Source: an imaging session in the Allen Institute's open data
# When a repeated film ends, a few cells near the top of visual cortex surge

For 27 minutes a running mouse watched the same 81-second film over and over. Then other films took its place. Most neurons in its primary visual cortex met the change with a slight fall in activity. But about a hundred continuously active cells near the surface, probably inhibitory interneurons, doubled their average calcium signal and stayed high for about five minutes. Across cells of this kind, those that had faded most during the repetition came back most strongly. The change may reflect arousal as much as novelty.

The same column of cortex showed two other things. Its response to a given scene came in a range of versions, and the population could jump from one to another in a fraction of a second. And visual signals appeared first in a thin band, probably the input layer, tens of milliseconds ahead of the cells above and below.

## The circuit and the experiment

From other work, signals from the eye reach primary visual cortex through the thalamus, chiefly in layer 4, and pass on to layers 2/3 and 5. Excitatory cells there fire selectively for particular visual features. A minority of inhibitory cells regulates them. Layer 1, at the surface, holds few cell bodies, nearly all inhibitory, among the dendrites of deeper cells and axons from distant brain regions. It is a place where context and arousal can alter how an image is processed.

This Allen Institute session followed 2,043 neurons in a five-month-old female mouse, head-fixed on a running disc. A calcium indicator confined largely to cell bodies, jGCaMP8s, was expressed in excitatory and inhibitory neurons alike. Eight planes, each 400 µm across and at nominal depths of 40 to 320 µm, were imaged 10.7 times a second. Activity is given as the fractional rise in fluorescence (ΔF/F) or as firing inferred from it.

The session belongs to the opening, passive stage of a learning study, with no task or reward. The mouse saw 26 minutes of films shown once each, then 20 showings of one film (the loop), then 24 more minutes of films shown once. It hardly ever stopped running: it exceeded 5 cm/s for 99.7% of the time, averaged 27 cm/s and covered about 1.25 km. Everything below therefore describes cortex during locomotion. Neither pupil measurements nor the pictures themselves were available.

The neurons ranged between two styles of activity, with no sharp boundary, and were divided by how they behaved before the loop began. The 1,812 sparse cells produced isolated bursts from a quiet baseline. The 231 continuous cells fluctuated up and down all the time. In genetically labelled mice, the first style is typical of excitatory pyramidal cells and the second of interneurons (Dipoppa et al., 2018, Neuron). The anatomy here agrees: continuous cells made up 41 of the 56 cells in the top plane, presumably layer 1, but only 10% of the cells beneath. Their identity is nonetheless an inference. It is least secure in the four deeper planes, where continuous cells on average rose and fell with the sparse ones and may include busy excitatory cells.

## Superficial continuous cells surge when the loop ends

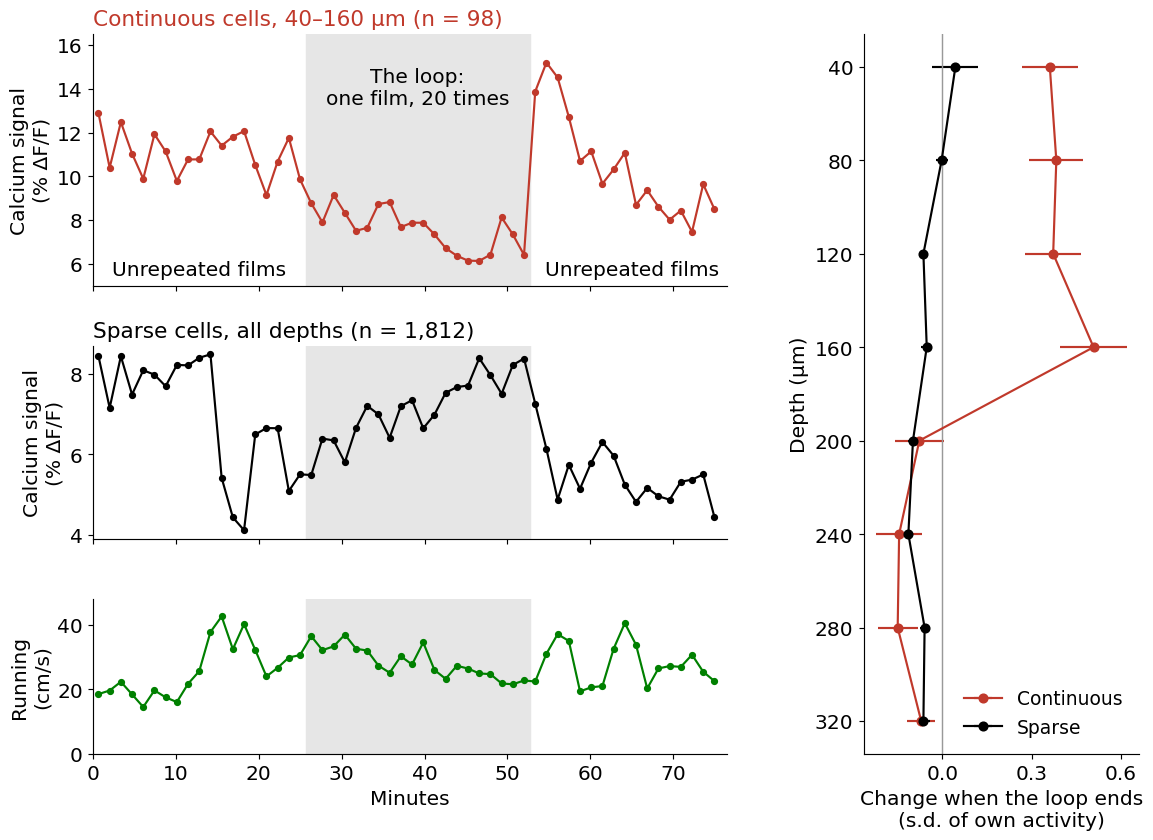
The 98 continuous cells between 40 and 160 µm averaged 6.4% ΔF/F during the last showing and 13.9% during the next 81 seconds. Their inferred firing rose by 64%, and 76 of them increased. The group's rise was twice as large as at any other moment of the session. For a third of these cells it was their largest such rise, which was true of only 2% of the sparse cells in the same planes.

More than half of the rise made up ground lost during the loop, and the rest was overshoot. The group had averaged 10.8% ΔF/F in the four minutes before the loop and reached 14.5% in the four minutes after it. It took five to six minutes to return to the earlier level. The effect also had a floor, seen at the right of the figure. It was of similar size in each of the four upper planes and, on average, absent from 200 µm downward.

Running speed did not trigger it, since the mouse ran at 22.7 cm/s before the change and 22.4 cm/s after. About a minute later, however, the mouse sped up to 34 cm/s, and the surge subsided as that bout ended, so the two may have shared a cause. Equally fast bouts at other times left the group at only 11–12% ΔF/F. Nor did the surge come from the glow of surrounding axons and dendrites. Raw fluorescence rose by 4.2% in these cell bodies and by 0.2% in the tissue around them.

A likely source is an input that reaches superficial interneurons when the situation changes, either feedback from higher cortex or a neuromodulator. Interneurons expressing the peptide VIP are known to be driven by novel images and suppressed by familiar ones (Garrett et al., 2020, eLife), and they are candidates, as are layer 1 interneurons. But the loop ended only once, and the content of the films could have contributed. The continuous cells that dropped most as the loop began tended to rise most when it ended (rank correlation −0.59), as they would if that film simply suited them poorly.

## What a cell does during repetition predicts its rebound

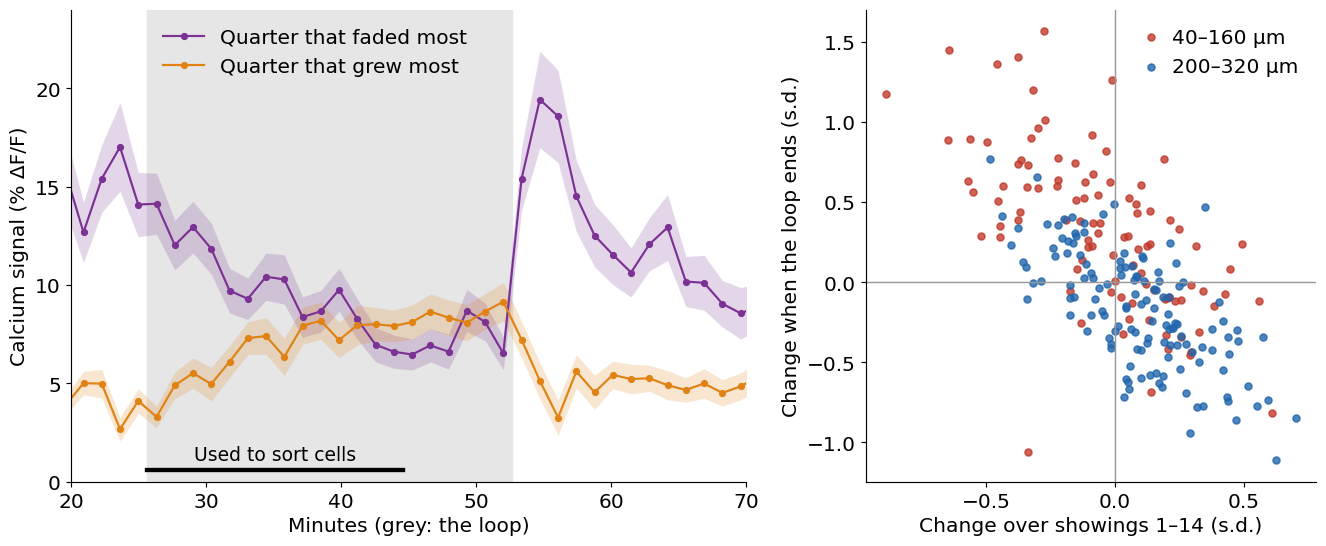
The continuous cells did not habituate as a body. The upper group's average calcium signal sagged during the loop, but only about half of its cells declined. Cells moved in opposite directions, and the end of the loop undid both movements.

The quarter of continuous cells that faded most over the first 14 showings went from 13.0% ΔF/F in the first three showings to 7.8% in the last three. They then jumped to 17.8%, with 50 of 58 rising. The quarter that grew most went from 4.6% to 8.6% and then dropped to 5.2%, with 49 of 58 falling. Fading cells tended to lie higher, at a median depth of 140 µm against 240 µm.

Across all 231 cells, the early trend predicted the later step with a rank correlation of −0.67, although the two came from separate stretches of time. Moments away from this transition produced weaker reversals, reaching about −0.5. Sparse cells showed the same relation more faintly (−0.33). Bleaching or slow loss of focus would not reverse on cue.

Arousal is the serious rival. The mouse slowed from 34 to 22 cm/s over the loop, and the cells had already parted ways once without any repetition. During a long bout of fast running about ten minutes before the loop, the cells that would later grow lost half their signal, while those that would fade held steady. A cell's change in that bout predicted its step at the end of the loop (0.7) as well as its fading did. Allowing for each cell's speed sensitivity and depth still left a link of −0.57 between fading and rebound, but speed is an incomplete measure of arousal. Repetition may be moving these cells between states that the cortex also visits for other reasons.

Opposed inhibitory populations are known from experiments lasting days. Parvalbumin interneurons disengage as a grating becomes familiar, while somatostatin interneurons become more active (Hayden et al., 2021, Journal of Neuroscience). In auditory cortex, somatostatin cells also restrain layer 1 interneurons (Abs et al., 2018, Neuron). One guess is that the growing cells here include somatostatin cells that progressively suppress the fading ones. The recording shows opposed time courses within half an hour, but it cannot show a connection, or that the growing cells are inhibitory.

## The sparse majority regains activity during the loop

Simple fatigue would predict weaker responses to a film seen 20 times. The sparse cells did the opposite. Their inferred firing, with each cell counted equally, rose by 22% between the first three and last three showings, and 69% of them increased. The climb went hand in hand with the mouse's slowing, although allowing for running speed left a rise of 20%. Firing then fell by 13% in the four minutes after the loop, and by the final quarter of an hour it was 26% below its late-loop level.

This need not mean that synapses strengthened. The climb only restored the level these cells had held during the first quarter of an hour. They had dropped from that level about two minutes into the long bout of fast running, well before the loop. In that first block of films, sparse cells fired 17% less at speeds above 35 cm/s than at 15–25 cm/s. In the final block the same comparison showed no difference, so speed alone does not set their firing.

A plausible reading is that this cortex, in an animal already running, moved between a more alert state with restrained excitatory firing and a more settled state with freer firing. Monotony would favour the second. Layer 1 interneurons could supply part of the restraint, whereas VIP cells mainly release excitatory cells from inhibition. The superficial group cannot supply all of it, since it showed no surge when the sparse cells dropped during that first fast bout.

## The film's signature is precise and drifts little

These slow changes rode on a dependable visual response. All but one of the 2,043 cells followed the repeated film better than chance. For the median cell, two single showings correlated at 0.40, with values of 0.34 to 0.44 across depths. A typical sparse cell packed half its activity into 9 of the film's 81 seconds, and a continuous cell into 16 seconds. One instant of population activity identified the moment in the film to within a tenth of a second on 84% of occasions, where chance is 0.4%. Such precision is expected when many cells each wait for a different feature to cross their small part of the visual field.

The pattern changed little with elapsed time. Sparse-cell patterns from consecutive showings correlated at 0.34, and those ten showings apart at 0.32. The last showing still resembled the first (0.37). What did change was consistency. The first six showings agreed with one another at 0.41, and the last six at only 0.29. Part of that disagreement came in brief episodes.

## One scene has a range of cortical versions

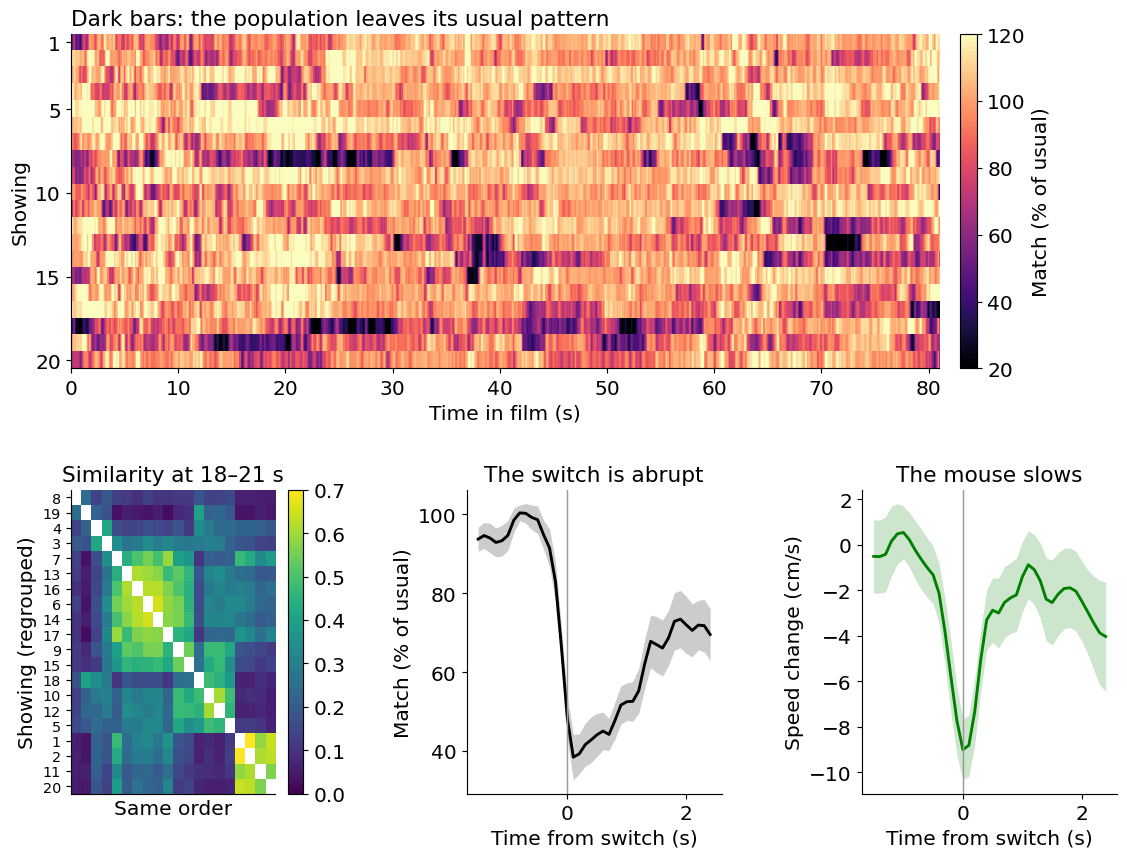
On 38 occasions the sparse population left its usual pattern, with its match to the other showings staying below 60% of normal for at least a second. These departures filled 6% of the loop. They lasted a median of 1.6 seconds, and the longest almost 12. Four fell in the first six showings and 34 in the remaining fourteen, with about half in just three showings. The upper and lower halves of the column gained and lost their match together (correlation 0.82), which independent noise in single cells did not reproduce.

The cortex had not gone quiet. Total firing during departures was 105% of normal for those scenes, but it came from a different mix of cells. That mix was itself repeatable. In 35 of the 38 departures, one other showing, picked using the upper cells, matched the lower cells better than the average of all 19 other showings did (0.42 against 0.24).

Ordinary showings differed too. In one especially clear example, 18 to 21 seconds into the film, showings 1, 2, 11 and 20 shared one pattern (correlation 0.62). Six others shared a second (0.56), and the two families agreed at only 0.29. The cortex thus returned to its first version of the scene about 26 minutes later. In most scenes, though, the versions shaded into one another. With the showings lined up by their likeness in the upper cells, agreement in the lower cells fell steadily, from 0.48 between neighbours to 0.30 eight places apart and 0.13 sixteen places apart.

About half of the departures began sharply. At these 20 onsets, the match fell from about 90% to 40% of normal within 0.4 seconds. At the same moment the mouse briefly slowed, by 8 cm/s on average and in 17 of the 20 cases. The more gradual departures came with no consistent slowing. A jolt of the brain out of focus is an unlikely cause. It would brighten and dim the same cells each time, whereas the changes in different departures agreed only within the same scene (0.44, against 0.02 between scenes). Nor was the response merely early or late, since allowing a time shift barely improved the match.

The most economical explanation is gaze. An eye movement would put a different part of the picture onto every receptive field at once, leave total activity about the same, and restore an old pattern whenever the eye returned. A range of eye positions would give a graded range of versions. Head-fixed mice are known to make rapid eye movements together with attempted head turns (Zahler et al., 2021, eLife), which could account for the check in running. Without eye position this remains a hypothesis. It fits the wider finding that changing behaviour contributes to apparent drift in visual responses (Sadeh and Clopath, 2022, eLife).

## A thin band responds before the cells above and below

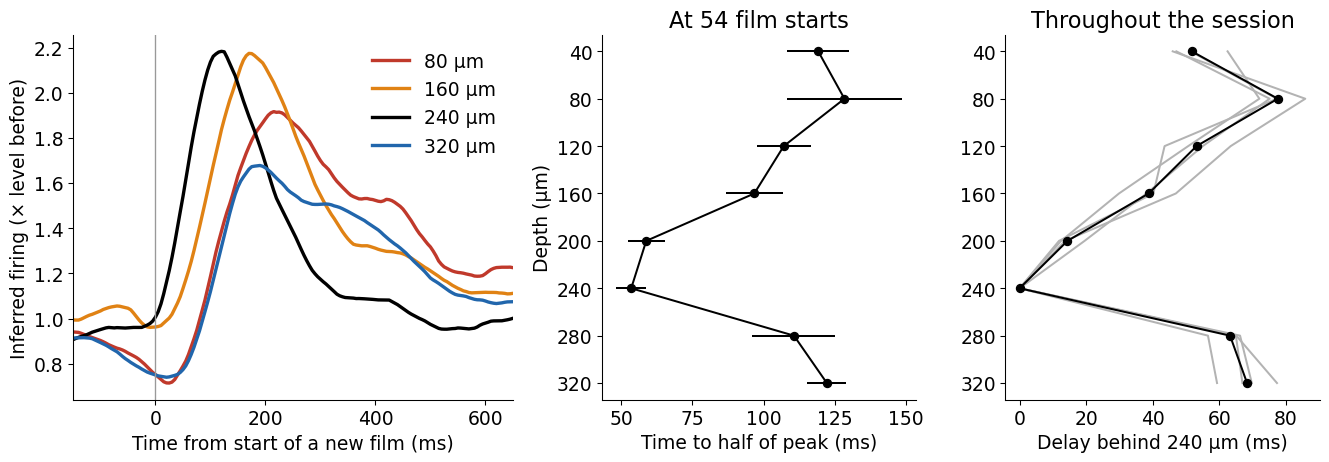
When a new film began, population firing nearly doubled, peaked at about 170 ms and was within 10% of its former level by 600 ms. This brief response probably reflects a sudden change of input, followed by adaptation and inhibition.

The depths did not respond together. Averaged over 54 film starts, cells at 240 µm reached half their peak at about 54 ms and those at 200 µm at 59 ms. Cells at 160, 120, 80 and 40 µm followed at 97, 107, 128 and 119 ms. Below the leading band the delay appeared abruptly, with 111 ms at 280 µm and 122 ms at 320 µm. These are averages finer than one imaging frame, so their differences are more trustworthy than their absolute values.

Much the same order held for rapid fluctuations in every quarter of the session. The 240 µm plane led the 80 µm plane by 78 ms and the 280 µm plane by 63 ms. Scanning order cannot explain this. The 120 and 240 µm planes were scanned simultaneously and still differed by 53 ms, whereas signals that appeared to come from one cell in two planes differed by a median of only 6 ms.

This is the sequence expected if thalamic input arrives at 200–240 µm and then recruits the layers above and below. Layer 4 is usually placed deeper, so the nominal depths may understate the true position, or the cortex under this window may be thin. Consistent with that, cell bodies were already densely packed at 80 µm, were smallest at 240–280 µm and were larger again at 320 µm. The delays far exceed that of a single synapse. They may reflect activity building up in local networks, but calcium transients were also briefest in the leading band, so slower signals elsewhere could exaggerate them. If the leading band is layer 4, the surge at the end of the loop belonged to the layers above it.

## The film also paces the mouse

Although nothing was at stake, running followed the film. Speed profiles from single showings correlated weakly, at 0.15, but beyond the highest chance value of 0.08. The average profiles from the first and second halves of the loop correlated at 0.68. The mouse ran at about 30 cm/s through the middle of the film and 24 cm/s in its last 11 seconds, slowing there on 18 of 20 showings. One guess is that visual motion or brightness adjusted its pace reflexively.

Some activity locked to the film could therefore be related to movement. That share is probably small, because second-to-second differences in speed explained only 0.2% of the median cell's variation between showings.

## What this adds up to

In this one mouse, the identity of the active cells tracked the picture with sub-second precision, while the balance between cell groups shifted over minutes, both with what the animal had been watching and with its own state. The clearest sign that monotony had ended came from about 5% of the recorded neurons, and it would have been lost in the population average. Whether those cells signal novelty itself, the arousal that novelty brings, or a preference among films would take repeated transitions, pupil measurements and molecular identification to settle.

